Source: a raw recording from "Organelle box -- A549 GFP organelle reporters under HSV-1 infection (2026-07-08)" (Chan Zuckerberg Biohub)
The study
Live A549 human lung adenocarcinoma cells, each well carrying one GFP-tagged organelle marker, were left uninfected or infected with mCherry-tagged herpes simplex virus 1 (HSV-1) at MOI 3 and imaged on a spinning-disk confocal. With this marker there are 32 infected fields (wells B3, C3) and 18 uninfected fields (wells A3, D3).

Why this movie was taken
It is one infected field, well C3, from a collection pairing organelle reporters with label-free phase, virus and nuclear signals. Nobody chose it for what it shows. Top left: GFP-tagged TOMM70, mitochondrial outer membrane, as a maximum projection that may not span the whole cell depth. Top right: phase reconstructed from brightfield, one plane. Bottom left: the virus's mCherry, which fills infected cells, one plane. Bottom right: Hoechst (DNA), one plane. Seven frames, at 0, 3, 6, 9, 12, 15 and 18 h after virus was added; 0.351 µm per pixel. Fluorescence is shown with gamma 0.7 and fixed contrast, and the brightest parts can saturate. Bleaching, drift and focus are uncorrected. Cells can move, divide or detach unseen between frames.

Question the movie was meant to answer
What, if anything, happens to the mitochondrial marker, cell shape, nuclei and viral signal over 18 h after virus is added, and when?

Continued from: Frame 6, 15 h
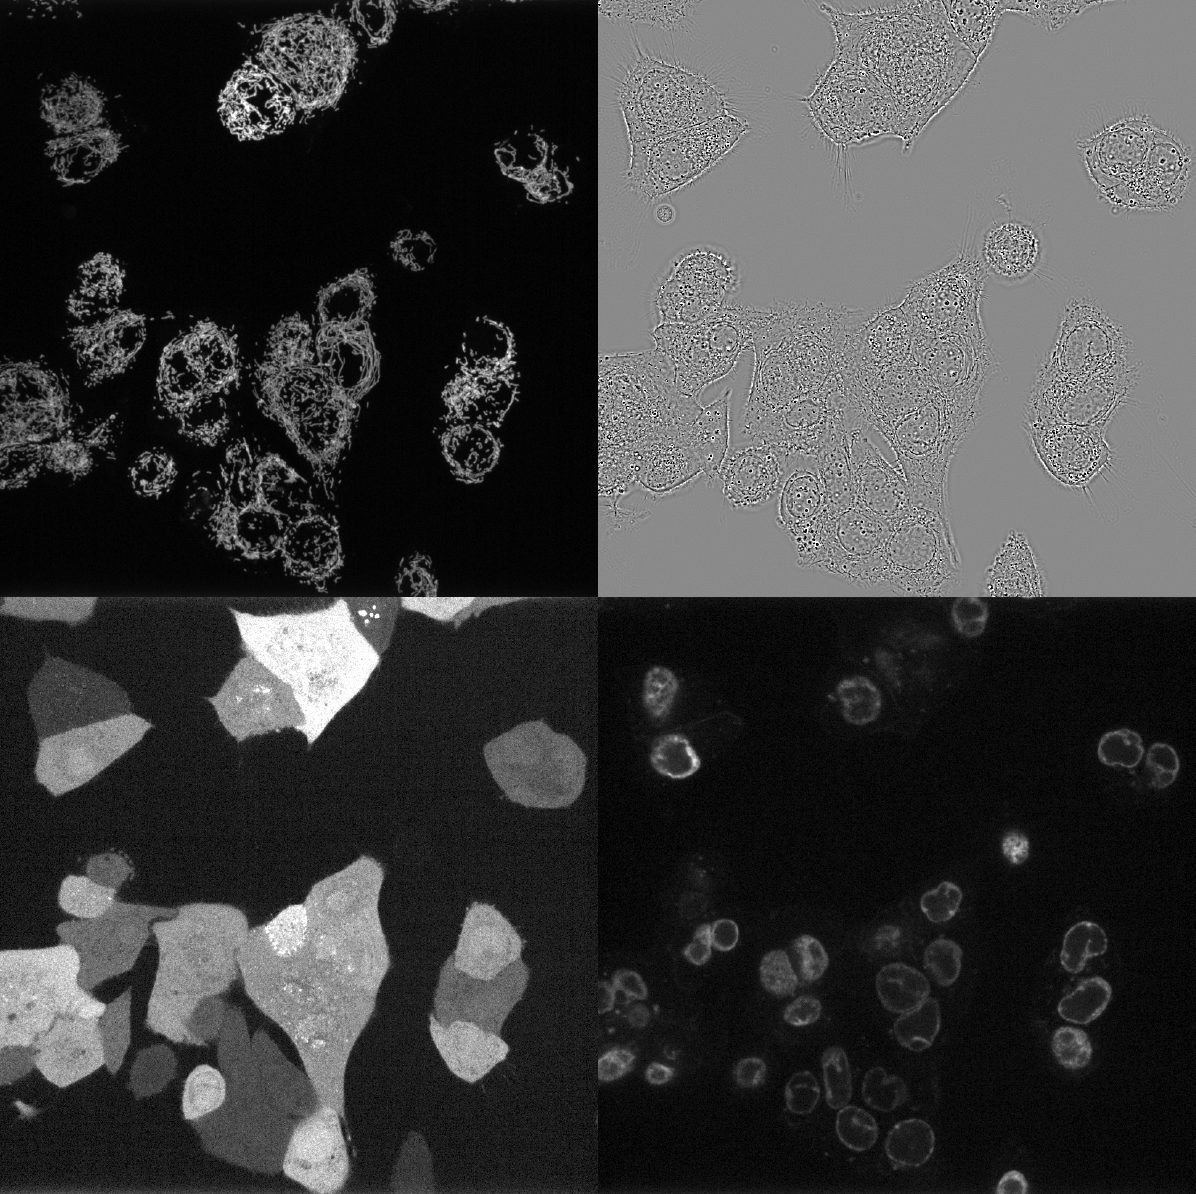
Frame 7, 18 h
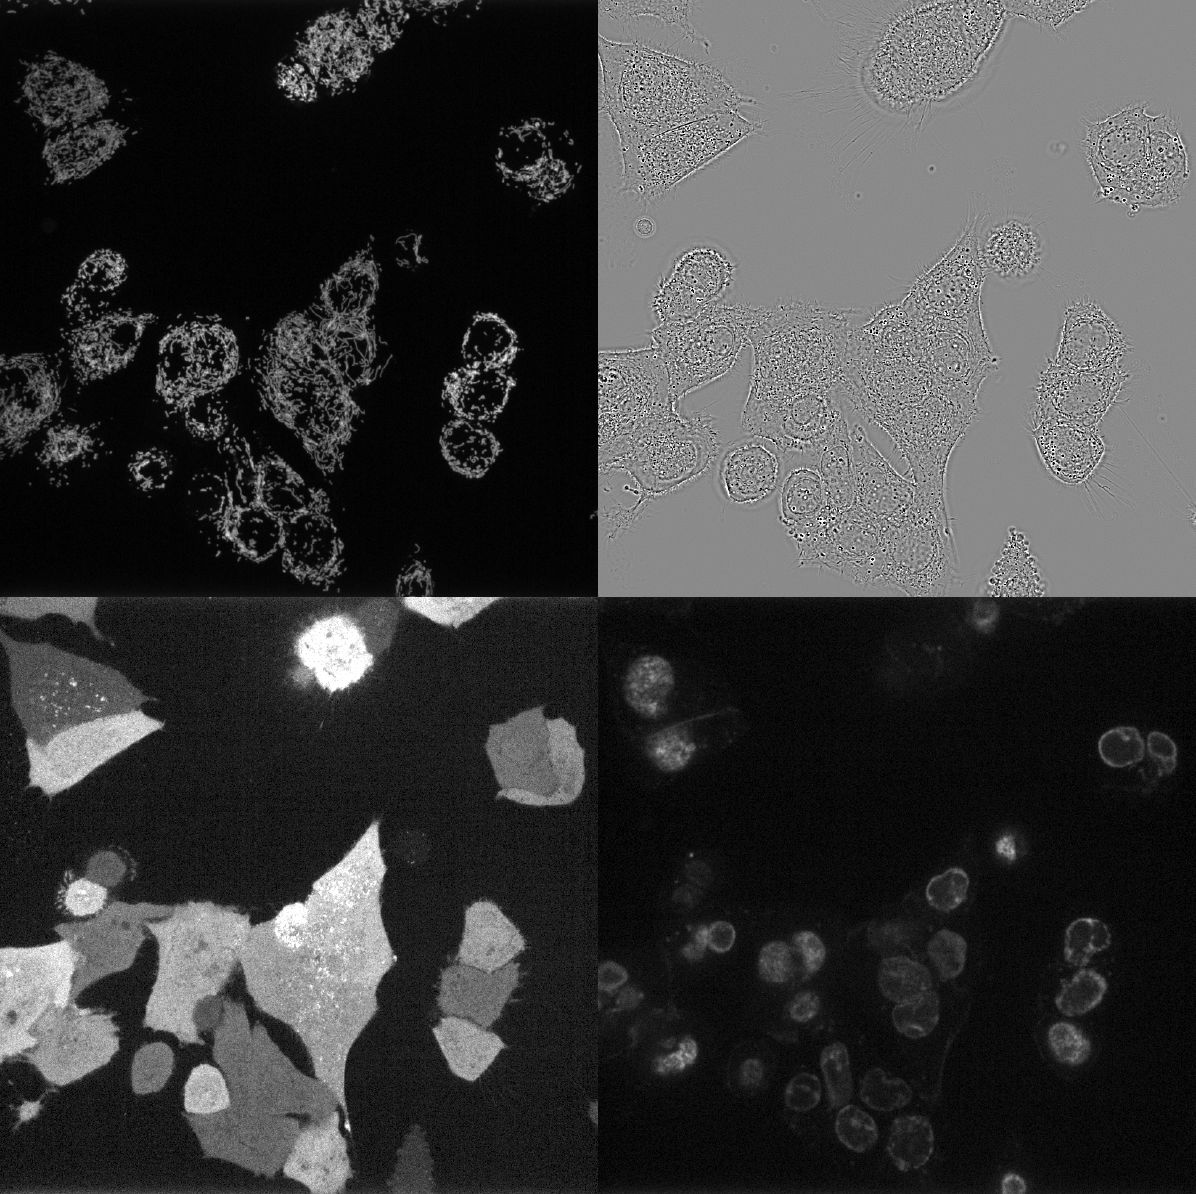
Late infection is now deforming some cells without destroying the field. The brightest top-island cell has pulled in and rounded, leaving long retraction fibres, and its dimmer neighbour has drawn in against it, with only a small mCherry remnant in this plane and a shrunken mitochondrial cluster. Loss of adhesion and actomyosin contraction are probable causes. The upper-left pair instead spreads further as mCherry rises and puncta appear in its upper cell.

Mitochondrial shortening is now widespread, clearest in the top island and both upper pairs; right-island pieces ring the nuclei. The central island still keeps some long threads despite strong expression. Uninfected fields keep their mitochondrial lengths.

mCherry puncta look more scattered through the central island, though only one plane is seen. Its upper end is now clearly brighter than the rest, which argues against fully shared cytoplasm. The upper-right pair, nearly even at 15 h, shows a sharp border, so evenness alone is weak evidence for fusion.

The isolated round cell now has faint mCherry, tighter DNA and less TOMM70, so it is probably dying. Chromatin rims persist in many nuclei; blurred upper-left ones may be out of focus. No cell has visibly divided in any frame and nuclei have not increased, whereas uninfected fields show mitoses and gain many nuclei.

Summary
HSV-1 delivers its genome to the nucleus, expresses genes, and replicates there, so infected nuclei and cytoplasm should change before the cell fails. TOMM70 outlines mitochondria, whose shape reflects fusion, fission and transport. At 0 and 3 h, mCherry was undetectable, yet mitochondria had already lengthened in some cells. Viral expression became faintly visible in a few cells at 6 h, reached most islands by 9 h and rose unevenly to 18 h. Chromatin rims around darker interiors appeared in isolated nuclei at 6 h and became widespread by 9–15 h, consistent with growing replication compartments. Mitochondria shortened from 12 h and were short in most cells by 18 h, though the central island kept some long threads. Central-island mCherry evened out by 15 h, then became uneven again, so fusion is unproven. Cells withdrew mainly between 3 and 9 h, some respread, and at 18 h the brightest top-island cell rounded. No division was seen. Most cells remained attached, so this field shows extensive viral takeover without wholesale destruction.

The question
The movie answers much of it when set beside uninfected fields. Viral signal is clearest: absent at 0–3 h, faint at 6 h, widespread at 9 h and stronger through 18 h; uninfected fields stay dark. Nuclear chromatin moves toward the rim from 6–9 h, conspicuously by 15 h, a change not seen in uninfected nuclei. Mitochondria lengthen on average at 3 h, then shorten from 12 h to below their starting length at 18 h, unevenly between cells; uninfected fields hold nearly steady. TOMM70 signal per cell-covered area falls about 46% here and 42–43% in two other infected fields, against 13–27% in uninfected ones, so bleaching explains only part; host shutoff of reporter synthesis is a possible cause, but focus and cell thickness also matter. Cells cover 60% of the field at 0 h and 48% at 18 h, while uninfected cells divide and nearly fill theirs. Blebbing and retraction can precede local mCherry and can reverse. These comparisons tie the changes to infected wells; few wells and no intermediate frames limit causation.

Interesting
1. Chromatin remodelling appears while reporter is only just detectable. The uppermost right-island nucleus had a rim at 6 h, when its cell's mCherry was barely above background; the cell was bright at 9 h. I am moderately confident of the order, less of the cause, since reporter maturation adds delay; in Vero cells compartments coalesce and chromatin moves outward from about 4 h (PMC6832731). Frequent imaging with an ICP8 replication-compartment reporter, with and without a viral polymerase inhibitor, would test it.

2. Mitochondria first lengthen, then shorten. Three infected fields do this and three uninfected fields do not, so I am fairly confident of the trend, less of its mechanism. Other work reports longer mitochondria at 8–12 h in infected fibroblasts (PMC11045090), and a preprint reports inhibited fusion with smaller, perinuclear mitochondria (PMC13585023). Imaging every few minutes in mock-treated and infected wells, with OPA1 processing measured over time, would test a switch from fusion to net fission.

3. mCherry puncta cluster near nuclei at 15 h and look more scattered through the central island at 18 h. They could be assembly membranes moving outward or degradative vesicles. The redistribution is moderately clear, since one optical plane is seen; their identity is not. Imaging with capsid, trans-Golgi and LAMP1 markers, plus microtubule disruption, would distinguish these.

